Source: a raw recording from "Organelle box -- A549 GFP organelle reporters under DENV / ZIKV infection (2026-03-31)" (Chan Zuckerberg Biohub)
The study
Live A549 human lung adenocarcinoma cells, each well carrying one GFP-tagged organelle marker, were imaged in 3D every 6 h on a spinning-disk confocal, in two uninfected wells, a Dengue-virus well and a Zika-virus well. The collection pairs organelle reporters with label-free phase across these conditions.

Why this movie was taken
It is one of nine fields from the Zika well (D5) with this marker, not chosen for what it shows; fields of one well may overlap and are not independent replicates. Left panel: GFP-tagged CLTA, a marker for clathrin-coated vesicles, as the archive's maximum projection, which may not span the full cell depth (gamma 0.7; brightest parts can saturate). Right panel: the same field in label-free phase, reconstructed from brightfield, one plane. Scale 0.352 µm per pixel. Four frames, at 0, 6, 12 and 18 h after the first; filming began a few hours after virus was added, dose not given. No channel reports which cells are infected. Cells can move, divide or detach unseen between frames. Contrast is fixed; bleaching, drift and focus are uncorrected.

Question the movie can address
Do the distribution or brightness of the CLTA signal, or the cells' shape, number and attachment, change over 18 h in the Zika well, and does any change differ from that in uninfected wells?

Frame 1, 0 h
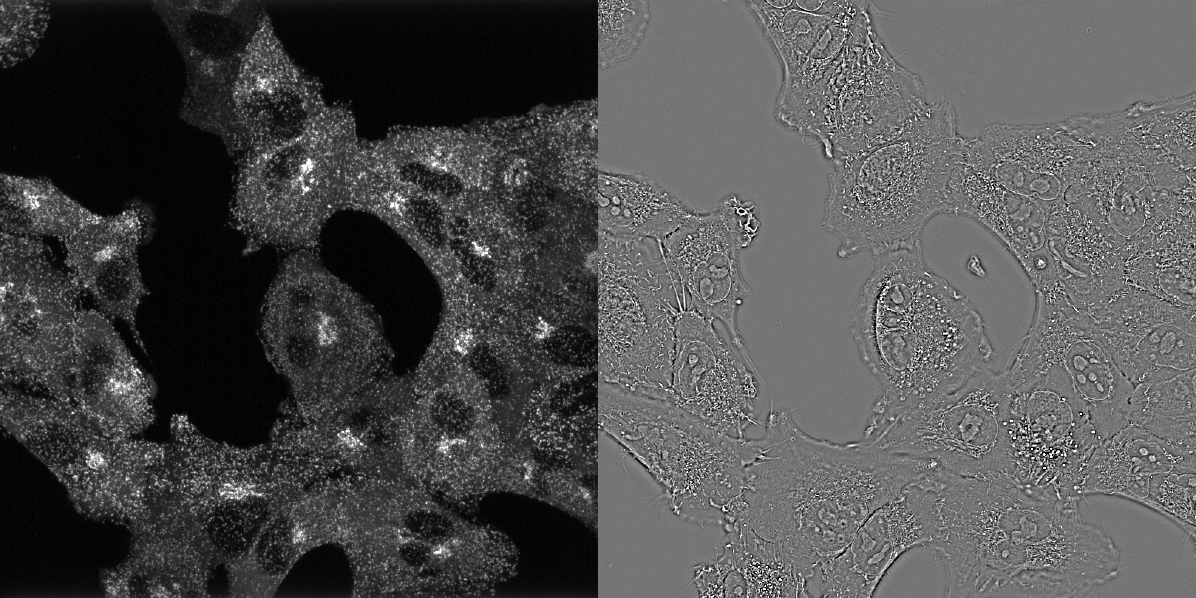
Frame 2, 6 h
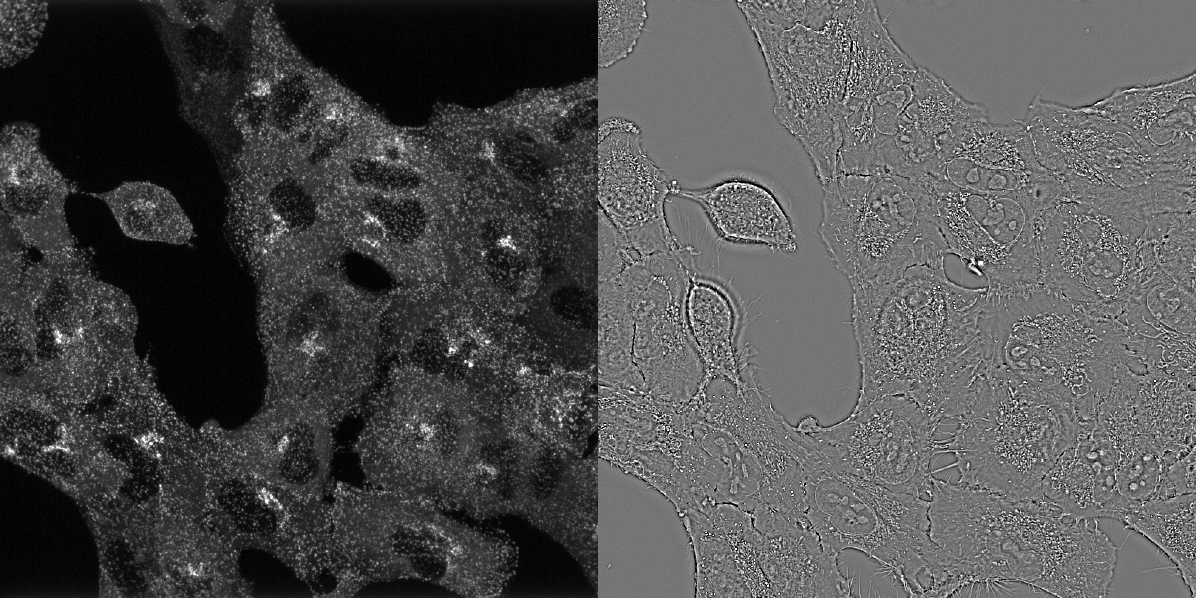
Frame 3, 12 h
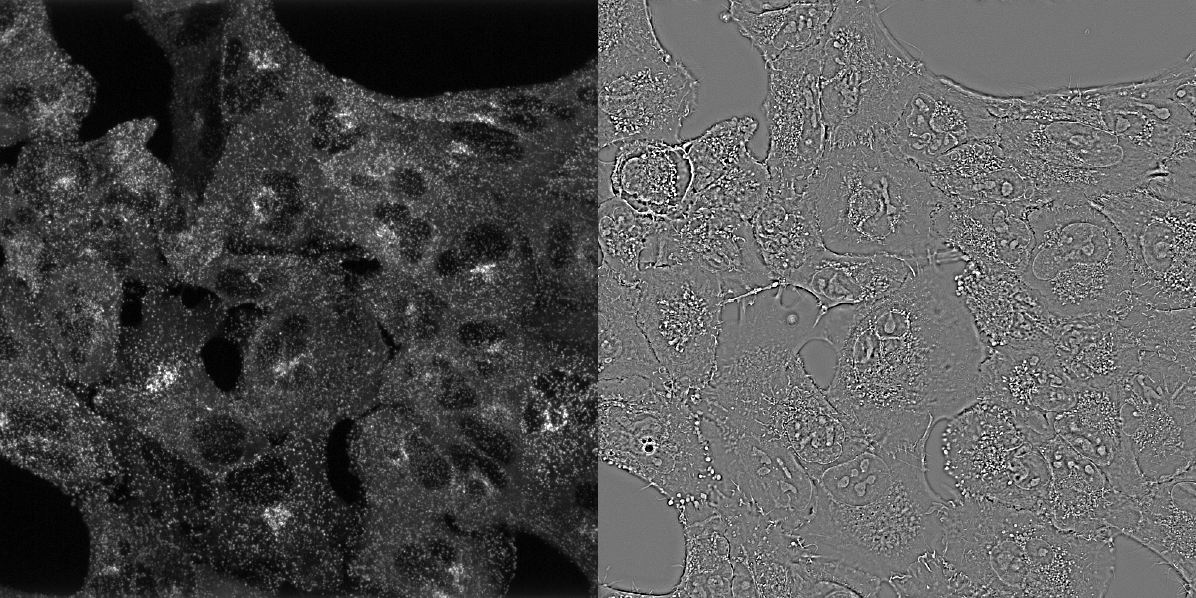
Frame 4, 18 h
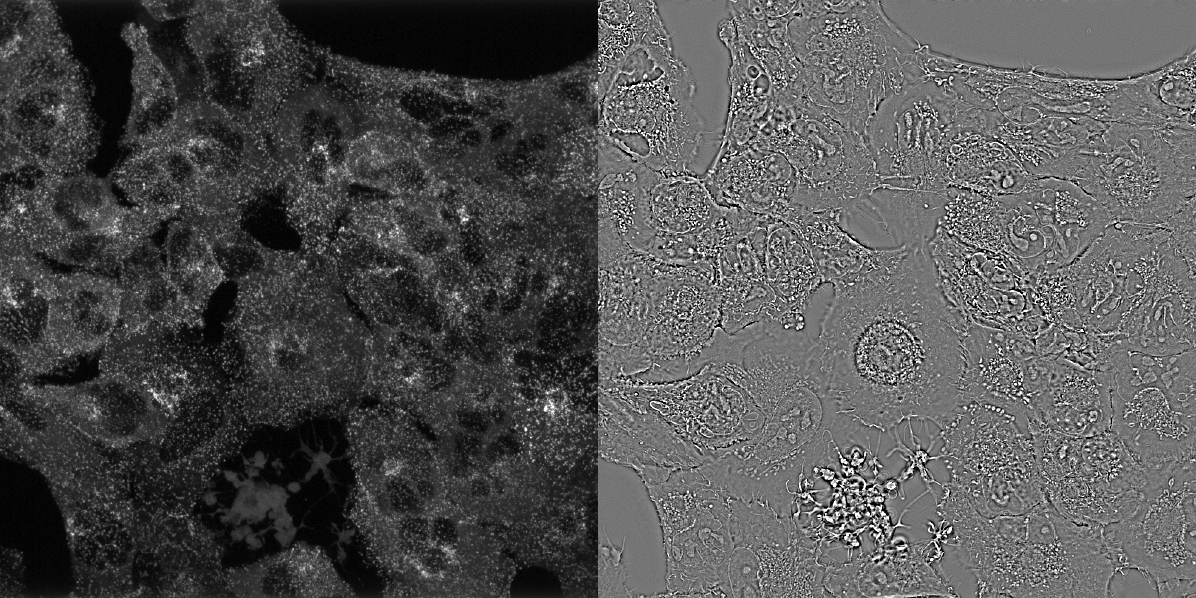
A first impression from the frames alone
Juxtanuclear clathrin shrinks or disperses while the fine puncta persist. Seen: compact bright CLTA clusters sit beside most nuclei at 0 h and are scarce, looser or broken at 18 h, while attached cells keep many fine puncta. My earlier measure put the bright-cluster share at 1.7% of cell area falling to 0.4%, with a smaller fall in three uninfected fields. Known: the trans-Golgi network (TGN) recruits clathrin through AP-1 and GGA adaptors, and peripheral pits through AP-2. Inference: the TGN/endosome pool is affected more than the surface pool, as expected if infection or stress fragments the Golgi or lowers Arf1/AP-1 recruitment. Crowding, cell height, bleaching of bright structures and well effects remain possible.

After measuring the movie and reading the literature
Clathrin hub beside nucleus loosens in virus wells
In four fields from one Zika-exposed and one Dengue-exposed well of lung cells, the bright clathrin cluster beside the nucleus weakened over 18 hours more than in two uninfected fields, while fine clathrin dots were largely kept; whether infection causes this is untested.

No channel marks infected cells, the Golgi or adaptors, and there is one well per virus, so cause and mechanism are untested; what follows is a well-level difference.

In A549 cells GFP-CLTA shows fine dots over the cell and a compact bright cluster beside the nucleus, presumably trans-Golgi network. The first reader reported that the cluster weakens while dots remain. A fixed grey threshold cannot show this: it falls 67-78% in all six fields, mostly general dimming.

Dividing by local cell signal removes uniform dimming. Strong-cluster area then falls 70-80% in 3 of 3 Zika fields and 94% in the Dengue field, against 24-33% in 2 of 2 uninfected fields. Among the strongest peaks, those above 2.8x local mean go from 45 of 60 to 22 of 85 in Zika, 17 of 18 to 2 of 26 in Dengue, and 23 of 27 to 29 of 43 uninfected. These are sampled peaks, not tracked cells. In the main field clusters are not fewer per area but smaller and weaker.

Could the imaging produce it? The archive's maximum projection may omit depth, and highlights clip. Clipping, scaling, offset or blur do not reproduce the difference, and fine dots keep most of their contrast. A projection effect from taller, crowded cells remains possible.

Several measures count against infection. Early Zika frames match the late control at similar coverage; one control falls below two Zika fields in one coverage band; in crowded areas one Zika field (7/16) is near a control (7/13); the controls differ from each other (p=0.03); bootstrap ranges slightly overlap. Still, pooled crowded areas give 15/60 Zika and 2/20 Dengue against 12/20 control, and sparse areas 7/25 and 0/6 against 17/23.

By eye, many nuclei in the one Dengue field are indented or lobed at 12-18 h around a granular mass, with CLTA loose there; this is uncounted and unclear in Zika. It fits a replication compartment displacing the Golgi. I favour Golgi/TGN loosening with its clathrin (about 60%); specific AP-1/Arf1 loss is only possible.

The nearest paper opened, PMC13517270, reports Golgi dispersal at the Zika replication compartment in fixed SNB-19 cells; PMC8699624 and PMC8648732 are similar. The record has no result. Searches found no time course of juxtanuclear clathrin in either infection. What is left as new is that live clathrin measurement, an expected extension. TGN46, AP-1 and envelope stains in density-matched cells, with more wells, would decide.

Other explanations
1. Bleaching/dimming: explains much of the absolute-threshold fall, but scaling leaves the ratio unchanged; an added offset gives 1.05 to 0.69%, not 0.21. Under 5% as full cause.
2. Saturation at 0 h: could hide part of the control decline. Clipping every frame at 160 still leaves a 56-81% fall in virus fields and no fall in controls. Under 5%.
3. Defocus: 2-3 px blur gives only 0.86-0.65% and cuts puncta contrast 3-6 fold; observed puncta contrast fell about 10% in the main field. About 3%.
4. Crowding/cell height: main rival for size, about 15-20%. Coverage in the main field rises from 62 to 85%; controls end at 70 and 52%. AGAINST my reading: early Zika frames at 60-70% coverage (0.58-0.65) match uninfected2_8 at 18 h (0.66); in local coverage 0.8-0.93 uninfected1_2 (0.36) falls below ZIKV_5 (0.52) and ZIKV_8 (0.89); in crowded areas ZIKV_8 (7/16 strong) is close to uninfected2_8 (7/13). FOR: in crowded areas pooled, Zika 15/60 and Dengue 2/20 against controls 12/20; in sparse areas Zika 7/25 and Dengue 0/6 against 17/23. Height unmeasured.
5. Well effect, generic stress or dying neighbours: one well per virus; debris in 3 of 3 Zika fields; the two controls differ (p=0.03). About 20%, cannot be excluded.
6. Mitosis: could explain single cells, unlikely for four fields.

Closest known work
Nearest: PMC13517270 (passages read): in ZIKV-infected SNB-19 cells the compact Golgi becomes dispersed at the surface or core of the replication compartment. Same: juxtanuclear Golgi loosening. Differs: fixed, other cell line, no clathrin passage found.
PMC8699624 (passages read): ZIKV viroplasm with GM130 Golgi at its core and around it at 24 h; no clathrin passage found.
PMC8648732 (passages read): DENV and ZIKV, 48 hpi, expand or spread GM130 staining in BHK-21, Vero and mosquito cells. Same: both viruses. Differs: cis-Golgi, fixed, no clathrin found.
PMC8435300 (passages read): Golgi barely visible by EM in ZIKV-infected glioblastoma cells.
PMC9133654 (passages read): CLINT1, a TGN clathrin adaptor, binds DENV NS3 and cotraffics with dengue; no cluster loss in the passages read.
PMC13288479 (term search): ZIKV/WNV aggresomes in A549; no match for Golgi or clathrin.
PMC7925091 (not opened; abstract): HCV fragments the Golgi. PMC5850324 (not opened; abstract): HCV release through AP-1/AP-4.
Left as new: a live, 18-h quantification of the juxtanuclear clathrin cluster in Zika and Dengue wells, with fine puncta largely kept.

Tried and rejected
Absolute threshold: falls 67-78% in all 6 fields. Share above 1.6x local mean: nearly flat everywhere. Cluster number per area: no consistent loss. Radial profiles: lower peak without a clear halo, so loss and scattering not separated. Dark-area fraction as nuclear proxy: no useful difference. Simulated blur, scaling and offset do not reproduce the size of the fall. No cell tracking: 6-h gaps make identities unsafe. 3D, height, and infection-matched tests cannot be run on these files.

